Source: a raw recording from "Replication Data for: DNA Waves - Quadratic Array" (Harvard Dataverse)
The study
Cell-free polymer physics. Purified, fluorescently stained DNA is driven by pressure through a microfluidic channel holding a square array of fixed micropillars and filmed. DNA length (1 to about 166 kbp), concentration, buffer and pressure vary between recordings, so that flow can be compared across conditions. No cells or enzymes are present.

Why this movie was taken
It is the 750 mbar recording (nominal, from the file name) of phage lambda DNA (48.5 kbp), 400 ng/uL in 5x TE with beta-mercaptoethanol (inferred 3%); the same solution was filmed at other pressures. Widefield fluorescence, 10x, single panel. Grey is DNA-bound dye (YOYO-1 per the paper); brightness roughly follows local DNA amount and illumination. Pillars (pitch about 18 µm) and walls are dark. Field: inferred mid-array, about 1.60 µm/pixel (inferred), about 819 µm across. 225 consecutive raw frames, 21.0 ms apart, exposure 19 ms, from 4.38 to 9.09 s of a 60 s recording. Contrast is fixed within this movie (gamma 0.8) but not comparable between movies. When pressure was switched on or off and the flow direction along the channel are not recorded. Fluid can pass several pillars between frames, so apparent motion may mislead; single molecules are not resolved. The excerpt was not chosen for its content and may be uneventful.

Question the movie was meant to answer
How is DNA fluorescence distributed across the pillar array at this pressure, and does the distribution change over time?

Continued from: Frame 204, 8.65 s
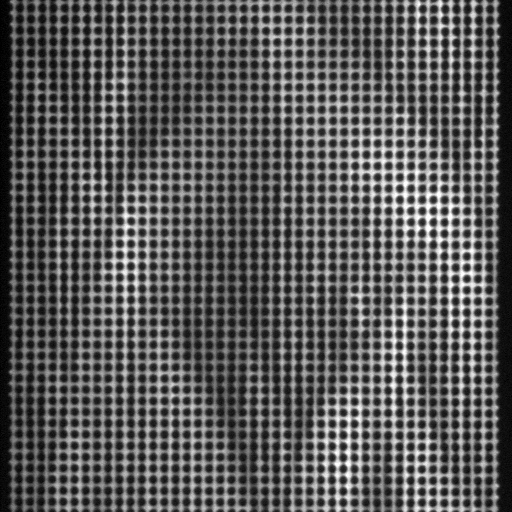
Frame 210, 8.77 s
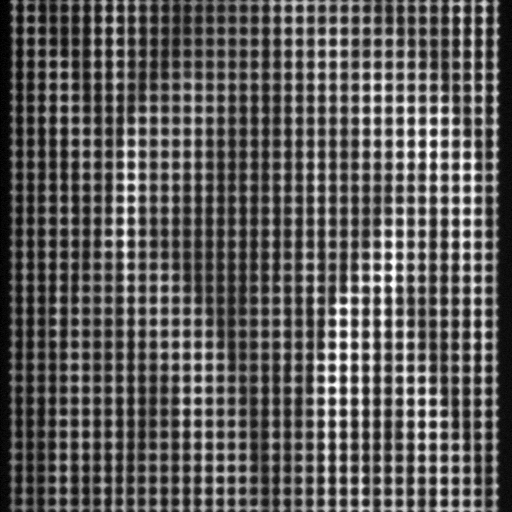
The DNA-poor pocket at the midline is being closed from behind by two DNA-rich arms, the right one much denser. On the right, the compact patch advances about 8 pillars in 0.13 s (roughly 1.1 mm/s) in nearly the same lanes and widens. It joins the narrow streak ahead, itself advancing 7 or 8, into one oblique band. Similar speeds suggest that carriage brings in most of this pattern, while the lanes between fill with arriving or locally gathered DNA.

Both closing arms lead toward the side walls and trail at the midline, opposite to the chevron ahead of the pocket. One fixed speed profile would not tilt both boundaries in opposite senses, so this supports shifting, probably elastic, organisation.

The left-hand core and the older right-hand wave's brightest part each gain about 6 or 7, so the rate difference I noted between the sides was brief. The left core meanwhile narrows to one or two lanes, and another DNA-rich patch enters near the right wall.

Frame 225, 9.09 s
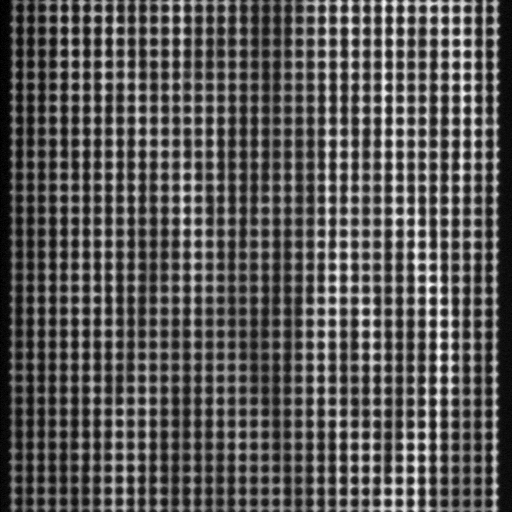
The DNA waves lose density and draw out along the flow, and the midline pocket is not closed as I expected. The dense right-hand patch begins to fray within about 0.15 s, leaving moderate enrichment over many lanes. The near-wall patch narrows into an oblique band and is now the richest region. Its brightest part hardly advances late on but passes to lanes nearer the wall, as a tilted band would when carried past.

The left-hand arm sharpens by about 8.9 s, then dims. Its front gains about 12 pillars in 0.2 s (roughly 1.1 mm/s) and its core keeps pace, so the arm moves as a unit while it narrows to a few lanes. Its brightening could be DNA gathering there or denser DNA arriving; its later dimming fits DNA being drawn out along those lanes.

Depletion now spans most of the midline, with moderate DNA following behind it and another patch entering on the right. Across the excerpt, DNA stays unevenly distributed in travelling waves whose density, tilt and side keep changing. This fits unsteady elastic flow, but chain tension remains inferred.

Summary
Pressure drives a crowded solution of overlapping lambda DNA coils around fixed pillars. The relaxation time reported for this DNA is 1.43 s (PMC10893274). If fluid moves at the patterns' speed, mostly 0.7 to 1.2 mm/s, a chain passes some 50 to 100 pillars in that time and cannot relax between them. Elastic tension could then destabilise the flow without inertia.

DNA was uneven from 4.38 s and travelled as successive rich and poor waves, each crossing the field in about a second. A mirrored pair formed a chevron from about 5.4 to 6.0 s, until its right arm left and a limb of one tilt slanted across the midline. One wave became compact and bright on the right at 6.40 s, then grew and passed mostly intact. Enrichment shifted left near 7.5 s and returned to the right wall by 7.85 s. Parallel oblique bands travelled together around 8.0 to 8.14 s, and an uneven chevron returned at 8.35 s. By 9.09 s the waves were thinner and drawn out beside a depleted midline. Most movement is steady translation along the flow; elastic tension is inferred.

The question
The movie answers clearly that DNA is unevenly distributed and that its distribution changes. DNA gathers into lane-bound streaks and into oblique bands of two opposite tilts, many lanes wide, beside DNA-poor strips. In the densest regions the gaps between successive pillars brighten more than the open lanes, so DNA also occupies zones that are otherwise depleted. The frames at 4.38, 6.40, 7.16, 8.14 and 9.09 s show five different arrangements, so illumination alone cannot explain the pattern. The movie shows no steady trend toward mixing or separation: waves are replaced, and midline depletion disappears and returns.

It only partly shows why. It cannot separate waves generated in this field from those formed upstream, tell DNA carried by fluid from a wave state passed between pillars, or measure chain stretching. It covers under 5 s at one pressure. In recordings of the same solution at 1000 and 2000 mbar the waves move faster, about 1.0 and 2.5 mm/s against 0.8 here, as expected if the flow sets their speed.

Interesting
First, the densest waves mostly lie right of the midline (6.40, 7.16, 8.14 s). Uneven feeding, a flow asymmetry or brighter illumination could cause this; the 1000 mbar recording leans to the same side and the 2000 mbar one only slightly, so a fixed illumination bias may contribute. I am confident of the bias in these frames, not its cause. Rotating the chip, reversing flow and correcting with a uniform dye would separate these.

Second, front tilts vary: the broad band trails toward the right wall at 8.14 s, whereas the front at 7.16 s leads there. One fixed speed profile would not do both, suggesting shifting coordination between lanes. In other square arrays such waves form a diamond pattern, with vortices between successive pillars that collect and shed DNA (PMC10893274). I am fairly sure of the tilts, less of elastic coupling. Tracer beads with fast velocimetry, and shorter DNA at matched mass concentration, would test it.

Third, patches brighten or fray within 0.1 to 0.2 s, far faster than diffusion over a pitch and well within the chains' relaxation time. This could mean filling and emptying of the zones between pillars, or arrival of differently loaded fluid. My confidence in local gathering is low. Higher magnification of a few pillars, with an inert reference dye and polarised fluorescence for chain alignment, would distinguish them.

